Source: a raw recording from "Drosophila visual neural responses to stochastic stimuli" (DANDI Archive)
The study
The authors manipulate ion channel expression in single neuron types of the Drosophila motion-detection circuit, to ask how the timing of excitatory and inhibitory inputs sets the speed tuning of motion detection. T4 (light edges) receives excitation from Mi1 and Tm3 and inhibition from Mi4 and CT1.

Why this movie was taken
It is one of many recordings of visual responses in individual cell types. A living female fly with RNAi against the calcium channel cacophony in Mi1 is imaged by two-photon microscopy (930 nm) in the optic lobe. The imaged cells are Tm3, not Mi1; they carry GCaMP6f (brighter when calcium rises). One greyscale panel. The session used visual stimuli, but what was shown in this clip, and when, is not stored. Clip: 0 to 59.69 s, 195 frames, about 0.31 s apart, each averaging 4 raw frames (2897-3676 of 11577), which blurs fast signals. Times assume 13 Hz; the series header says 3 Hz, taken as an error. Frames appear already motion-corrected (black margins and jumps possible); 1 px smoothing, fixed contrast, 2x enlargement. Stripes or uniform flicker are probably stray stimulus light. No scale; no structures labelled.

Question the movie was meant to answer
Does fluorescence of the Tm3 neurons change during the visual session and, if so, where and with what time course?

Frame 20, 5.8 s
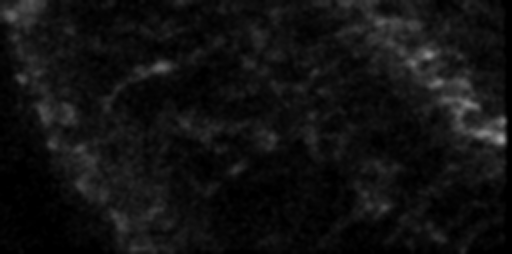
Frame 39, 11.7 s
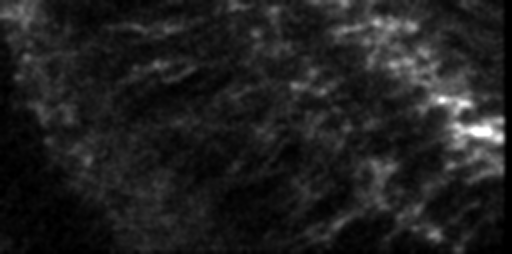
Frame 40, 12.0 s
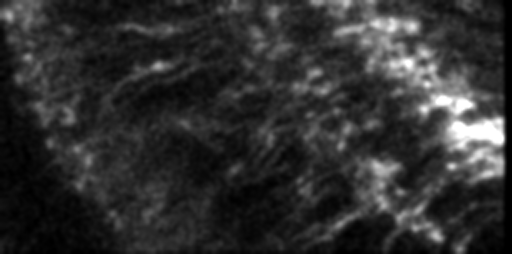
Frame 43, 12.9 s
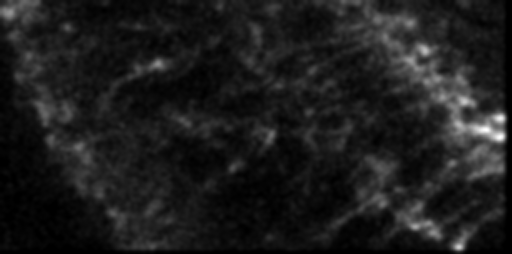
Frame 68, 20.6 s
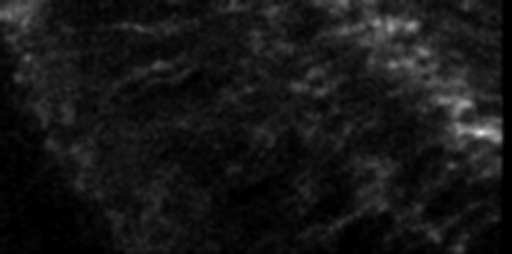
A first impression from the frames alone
The six main Tm3 peaks fall on an exact 33-frame grid. The peak times in the notes (1.8, 12.0, 22.2, 32.3, 42.5, 52.6 s) correspond to frames 7, 40, 73, 106, 139 and 172. Every interval is 33 averaged frames, or 132 raw frames, with no slip larger than one frame. Spontaneous bouts of behaviour or internal state would be expected to jitter more, so an external clock such as a repeated stimulus epoch is the better inference. If the intended period was a round 10 s, the raw rate would be about 13.2 Hz, which would help settle the 13 Hz versus 3 Hz header conflict. The regularity does not by itself separate calcium from movement driven by the same clock.

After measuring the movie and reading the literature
Tm3 brightness follows a ten-second outside clock
Fly visual neurons called Tm3 brighten once every 33 movie frames, about every ten seconds, and four of five other flies share this rhythm, so it most likely reflects a repeating stimulus schedule rather than anything the flies generate themselves.

The stimulus log, the full-length trace and the source Methods could not be consulted, so what follows establishes a rhythm and infers its cause.

Tm3 neurons in this fly brighten on a strict timetable. Six of six main peaks fall on a 33-frame grid: 7, 40, 73, 106, 139 and 172. None of 5000 random signals with the same short-term memory was as regular. Peak edges wander by about two frames, but the error does not accumulate; the fitted period is 131.6 raw frames. Averaging four raw frames hides finer jitter and could not create the rhythm.

The rhythm does not belong to this fly alone. Four of five other movies, across two genotypes, repeat at about 33 frames; each beats all 500 surrogates. The fifth, from early in its session, does not. It may show another stimulus block, repeating at 127 frames, but only 68 frames overlap. In the five rhythmic movies the image pattern flips every half-cycle. In the main movie the activity around the peak is alike between cycles (0.85), whereas the window with smaller transients is not (0.04). A fixed schedule of two five-second halves, one holding a stochastic sequence, explains this simply but remains inferred.

The first reader was probably right about an external clock. The imaging-rate argument is weaker. Assuming ten seconds gives 12.9 to 13.2 Hz in different flies, which does not separate 13.2 from the stated 13.0. The decay after each peak also suits 13 Hz better than 3 Hz.

The reader noted that regularity cannot separate calcium from movement. Both seem present here. The registration margin and left tissue edge move with the cycle, by one to two raw pixels. No in-plane shift converts one half's image into the other's (0.88 at best, against 0.98 or more between odd and even cycles), so focus changes, different cells become active, or both. Yet displacement alone probably does not make the flash: in six of six cycles the image returns through the same patterns while dim, and the same holds at matched margin widths. Two measurements soften this. Two of six returns had a bright transient nearby, and depth was never measured. Pixel-fixed traces from this fly would mix the two signals.

The nearest study I opened uses a 10 s epoch of two 5 s halves (PMC13211874). The grid is thus most likely a protocol signature, useful for recovering missing stimulus timing, not a biological finding. The stimulus log, the full trace and a calcium-insensitive red channel would settle it.

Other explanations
1. Spontaneous behaviour or internal state: about 4%. Against: same period in 5 of 6 flies, no accumulating drift, surrogate tests. AR(1) does not model a true internal oscillator, so the between-fly agreement is the stronger argument.
2. Acquisition or file artefact: about 4%. Against: no duplicate frames; no 33-frame period in rec_15982670; spatial content changes too. Four-frame averaging and excerpting could not create a 132-raw-frame period shared by separately placed clips (inference).
3. Peaks made only by movement or focus change driven by the same clock (compatible with the explanation above): about 10%. For: in the main movie the registration margin is cycle-locked (autocorrelation 0.63-0.64 at lags 33-99; 7.7-11.4 enlarged px by phase), the left tissue edge shifts about 3 enlarged px in 5 of 5 cycles tested, and no in-plane shift turns one half's image into the other's (r 0.82 to at best 0.88, against 0.98-0.99 for odd v even cycles), so a focus change or a different set of active cells is needed. Against: in 6 of 6 cycles the return through the same intermediate patterns is dim (47-60 v 81-105), and at matched margin widths it is also dim (50-56 v 76-96). Caution: PC1 partly reflects calcium, the margin is a coarse in-plane measure, and depth was never measured. Also 2 of 6 return transitions had a bright transient within 3 frames (88.5 and 101.2).
4. Stray stimulus light as main cause: about 3%. The dark corner rises only a few grey levels; the signal follows the arbors.

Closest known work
PMC13211874 (opened, passages only) is nearest: 5 s ON and 5 s OFF full-field flashes, a 10 s epoch for about 2 min, while recording C2/C3, T4/T5 or Mi1, plus a separate ternary white-noise stimulus. Same: a repeated 10 s visual epoch in two 5 s halves, fly optic lobe imaging. Differs: cells, stimulus known, no Mi1 cacophony RNAi. Left as new: only the recovery of an unrecorded schedule from these recordings, and the cycle-locked displacement in one fly.
PMC12214772 (opened, passages): brain motion confounds calcium fluorescence. Same general confound; freely crawling larvae, corrected volumetrically.
PMC7318612 (opening of abstract only): z-motion artefacts with motor behaviour in mice.
PMC9474608 (source): could not be opened.

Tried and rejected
Aligning phase across movies by raw frame number: main is about half a cycle from the two slowpoke movies, but start delays are unknown, so nothing is concluded. Reading the raw rate precisely: fits span 129-132 raw frames between flies, too wide to pick 13.2 over 13.0 Hz. In-plane movement as a general cause: margins and shifts show no consistent period in the other movies. In-plane shift as the cause of the two image patterns: raises r only from 0.82 to 0.88. Guessing another paper id failed. A registration call failed for a library reason and was redone.

